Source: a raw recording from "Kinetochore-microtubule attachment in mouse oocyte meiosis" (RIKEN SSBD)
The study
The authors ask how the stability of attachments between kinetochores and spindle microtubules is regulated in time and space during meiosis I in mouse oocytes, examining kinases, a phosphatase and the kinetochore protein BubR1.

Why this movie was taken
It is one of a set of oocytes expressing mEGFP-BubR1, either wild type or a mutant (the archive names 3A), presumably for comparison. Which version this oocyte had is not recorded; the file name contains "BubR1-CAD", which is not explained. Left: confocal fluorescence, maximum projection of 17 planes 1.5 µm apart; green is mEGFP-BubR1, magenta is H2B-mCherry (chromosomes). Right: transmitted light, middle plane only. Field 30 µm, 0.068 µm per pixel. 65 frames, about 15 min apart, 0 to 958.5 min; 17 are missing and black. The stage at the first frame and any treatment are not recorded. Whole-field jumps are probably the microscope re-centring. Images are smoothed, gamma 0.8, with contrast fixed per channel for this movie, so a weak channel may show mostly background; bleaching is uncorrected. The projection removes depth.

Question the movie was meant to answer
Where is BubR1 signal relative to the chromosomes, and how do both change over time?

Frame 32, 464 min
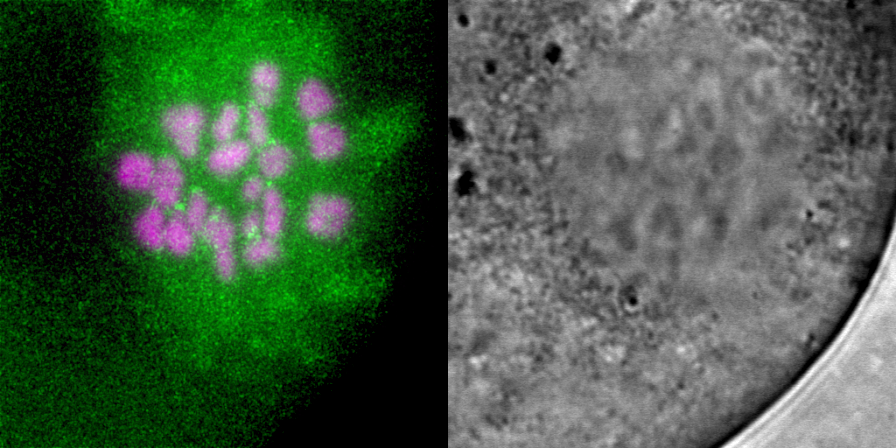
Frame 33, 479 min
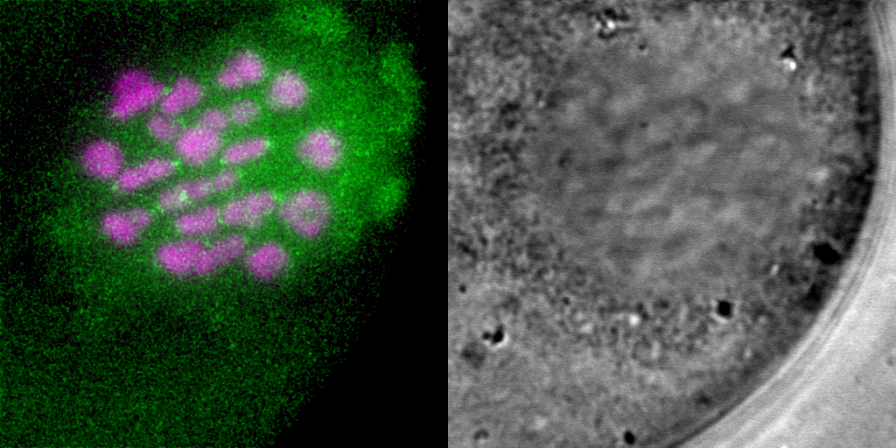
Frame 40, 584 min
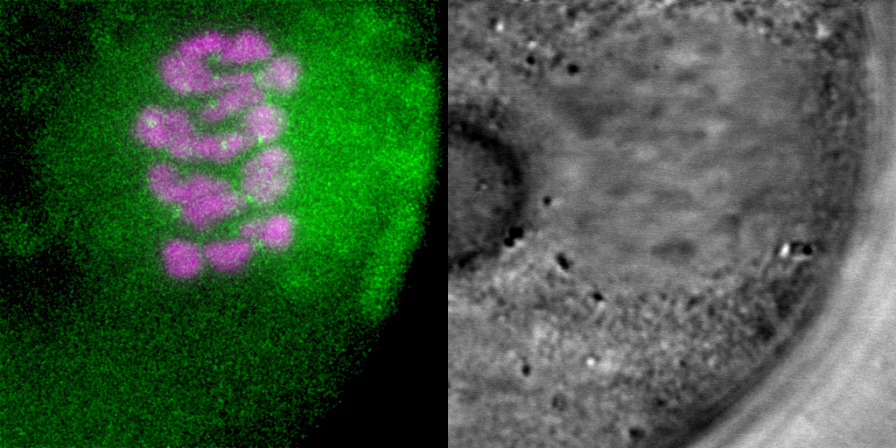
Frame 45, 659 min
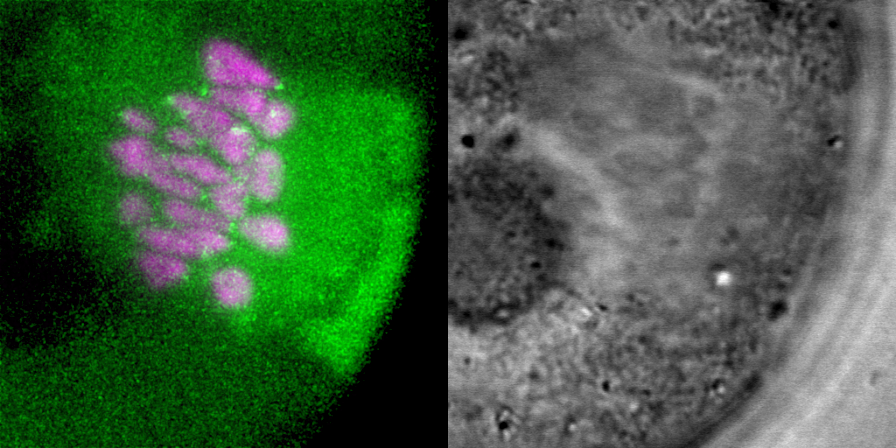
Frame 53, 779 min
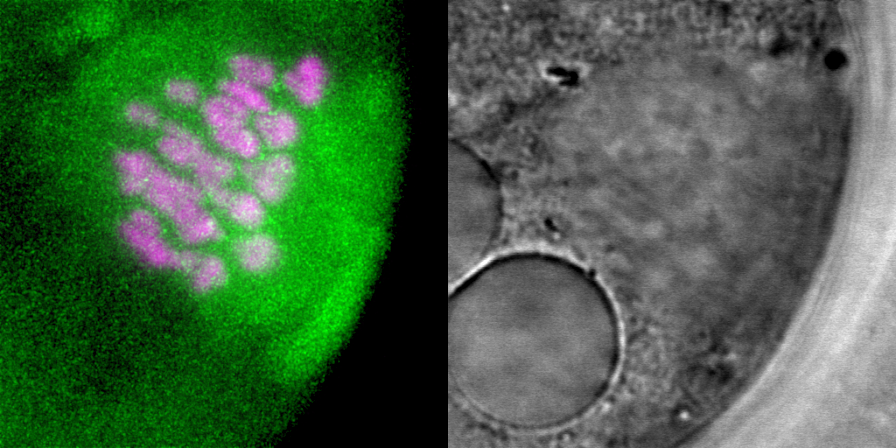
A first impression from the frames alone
A good metaphase plate forms and is then not held: the bivalents end as a looser, slanting band without anaphase. Seen: at 434 min the bivalents form a plate about 7-8 µm deep with BubR1 foci on both faces. After the abrupt change at 464-479 min they never regain that depth, staying about 10-14 µm deep to 958 min with no homologue separation. Known: a plate usually precedes anaphase, and congression is normally maintained. Inference: this may be a defect in maintaining alignment rather than achieving it, for example attachments that form and are later lost, weakening of a spindle pole, or ageing of the spindle during arrest. A permanently tilted spindle seen in projection is the main rival, since bivalents look shorter after 464 min.

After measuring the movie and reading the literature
Undivided mouse egg; plate loosening not established
One mouse egg of four did not divide during 16 hours of imaging, but the claim that its lined-up chromosomes then loosened rests on one unusually tight frame, and the later group is no deeper than in the eggs that divided.

Tests missing or negative come first. The decisive test, plate thickness along the true axis in the 17-plane stack, cannot be run on projections. An automatic test for strong tilt came out against it: chromosome texture length changes only from 2.18 to 1.97 µm (7 and 23 frames, p=0.14), although the same measure clearly detects the apparent end-on view in oocyte L18.

The finding joins two claims. The first, that this oocyte does not divide, is seen: no two-group figure and no polar body in the viewed frames to 958 min, with chromatin area staying at meiosis I size. It is 1 of 4 oocytes; the other three divided by about 480 min. The BubR1 version is unrecorded, so the cause is untested.

The second claim, that a good plate is formed and then not held, is not supported. The 7.3 µm plate is one frame. Depth was 10.1-10.4 µm at 374-389 min and already 9.35 µm at 449 min, a frame missing from the first reader's sheets. At 464-494 min the group measures 12.5-15.5 µm while its axis swings from 47° to 167°, then it re-compacts to 9.7-10.5 µm for 2 h and ends at 10.5-12.4 µm. On its shortest axis the late group is 8.8-11.9 µm deep, within the 8.0-12.3 µm of the last measured frames of 3 of 3 oocytes that went on to divide; their width, 15.7-17.7 µm, is also similar. By that standard it is not unusually loose.

Projection and excerpting could both have produced the impression: one tight frame served as the reference, frames are missing around it, and turning a disc in depth widens its projection. Ring-like bivalents and hand-picked rods (6.1 to 3.6 µm; 5.6 to 3.4 µm without cut ends) favour some tilt. Against tilt as the only cause are the automatic test, plate width growing from 13.5 to about 16.5 µm, a hand-picked ratio that implies more tilt than the depth allows, and weak brightness gradients. Modest real spreading therefore remains possible, about 0.2, and BubR1 contrast falls at the same step, though it partly recovers.

The nearest paper opened, PMC4319955, reports maintained alignment in control oocytes and arrest with misalignment under PLK1 inhibition. Loss of an established plate without a drug would be new, but is not shown here. The source paper itself could not be read.

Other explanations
1. Real modest spreading or weaker attachment (about 0.2). For: width grows by about 3 µm, depth rises from 9.7-10.5 to 10.5-12.4 µm after 659 min, BubR1 foci contrast falls, automatic test does not show strong tilt. Against: all dimensions lie within those of dividing oocytes; re-compaction for 2 h.
2. Strong tilt as the only cause (about 0.15 within the main explanation). For: axis swing, ring-like end-on bivalents at 479 and 884 min, hand-picked rods. Against: automatic rod length p=0.14.
3. Spindle ageing or cohesion fatigue (about 0.05). For: long time in MI. Against: abrupt change; no separated chromatids identified, though resolution is limited.
4. Missed anaphase I, chromosomes are MII (below 0.05). Against: no polar body in view, MI-sized chromatin area.
5. Cause of the arrest (BubR1 version, overexpression, light damage, ordinary culture failure): untested; version unrecorded, n=1.

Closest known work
Nearest opened: PMC4319955 (passages read). Live mouse MI oocytes; control alignment is maintained until anaphase I; PLK1 inhibition causes MI arrest with misalignment and shorter homologous kinetochore distance. Same: MI arrest, possible shorter bivalents. Differs: 3D kinetochore tracking, drug, displacement up to 16 µm. What would be new is a plate formed and later lost without a drug, and that is not established here.
PMC7072534 (passages read): review of the BubR1-PP2A-B56 timer; no such plate loss in the passages read.
PMC3149067 (passages read): chromosomes scatter after extended metaphase in mitotic cells; chromatid separation, not seen here.
PMC6680117 (passages read): 3D plate tracking in meiosis II eggs; the kind of measurement needed.
PMC7363986 (passages read): cites the source paper; vitrified oocytes, attachment errors and longer bivalents.
PMC8448345 (search abstract only): spindle rotation after MII, different stage.

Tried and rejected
Strong tilt as a proven cause: my first report leaned on hand-picked rods; the automatic autocorrelation test came out against strong shortening although it detects L18's apparent end-on view, so the claim is lowered. Watershed rod lengths: no clean shift. Transmitted-light correlation: 0.1-0.5 throughout, does not single out 449-479 min, so oocyte rotation and spindle rotation cannot be told apart. Transmitted-light coherence: 0.41, 0.30, 0.37 at 449, 464, 479 min, not decisive; wider transmitted-light texture was an impression and is withdrawn. H2B brightness gradient as depth cue: mostly 0-1.7 %/µm, inconsistent. True 3D thickness: cannot be run, no stacks.

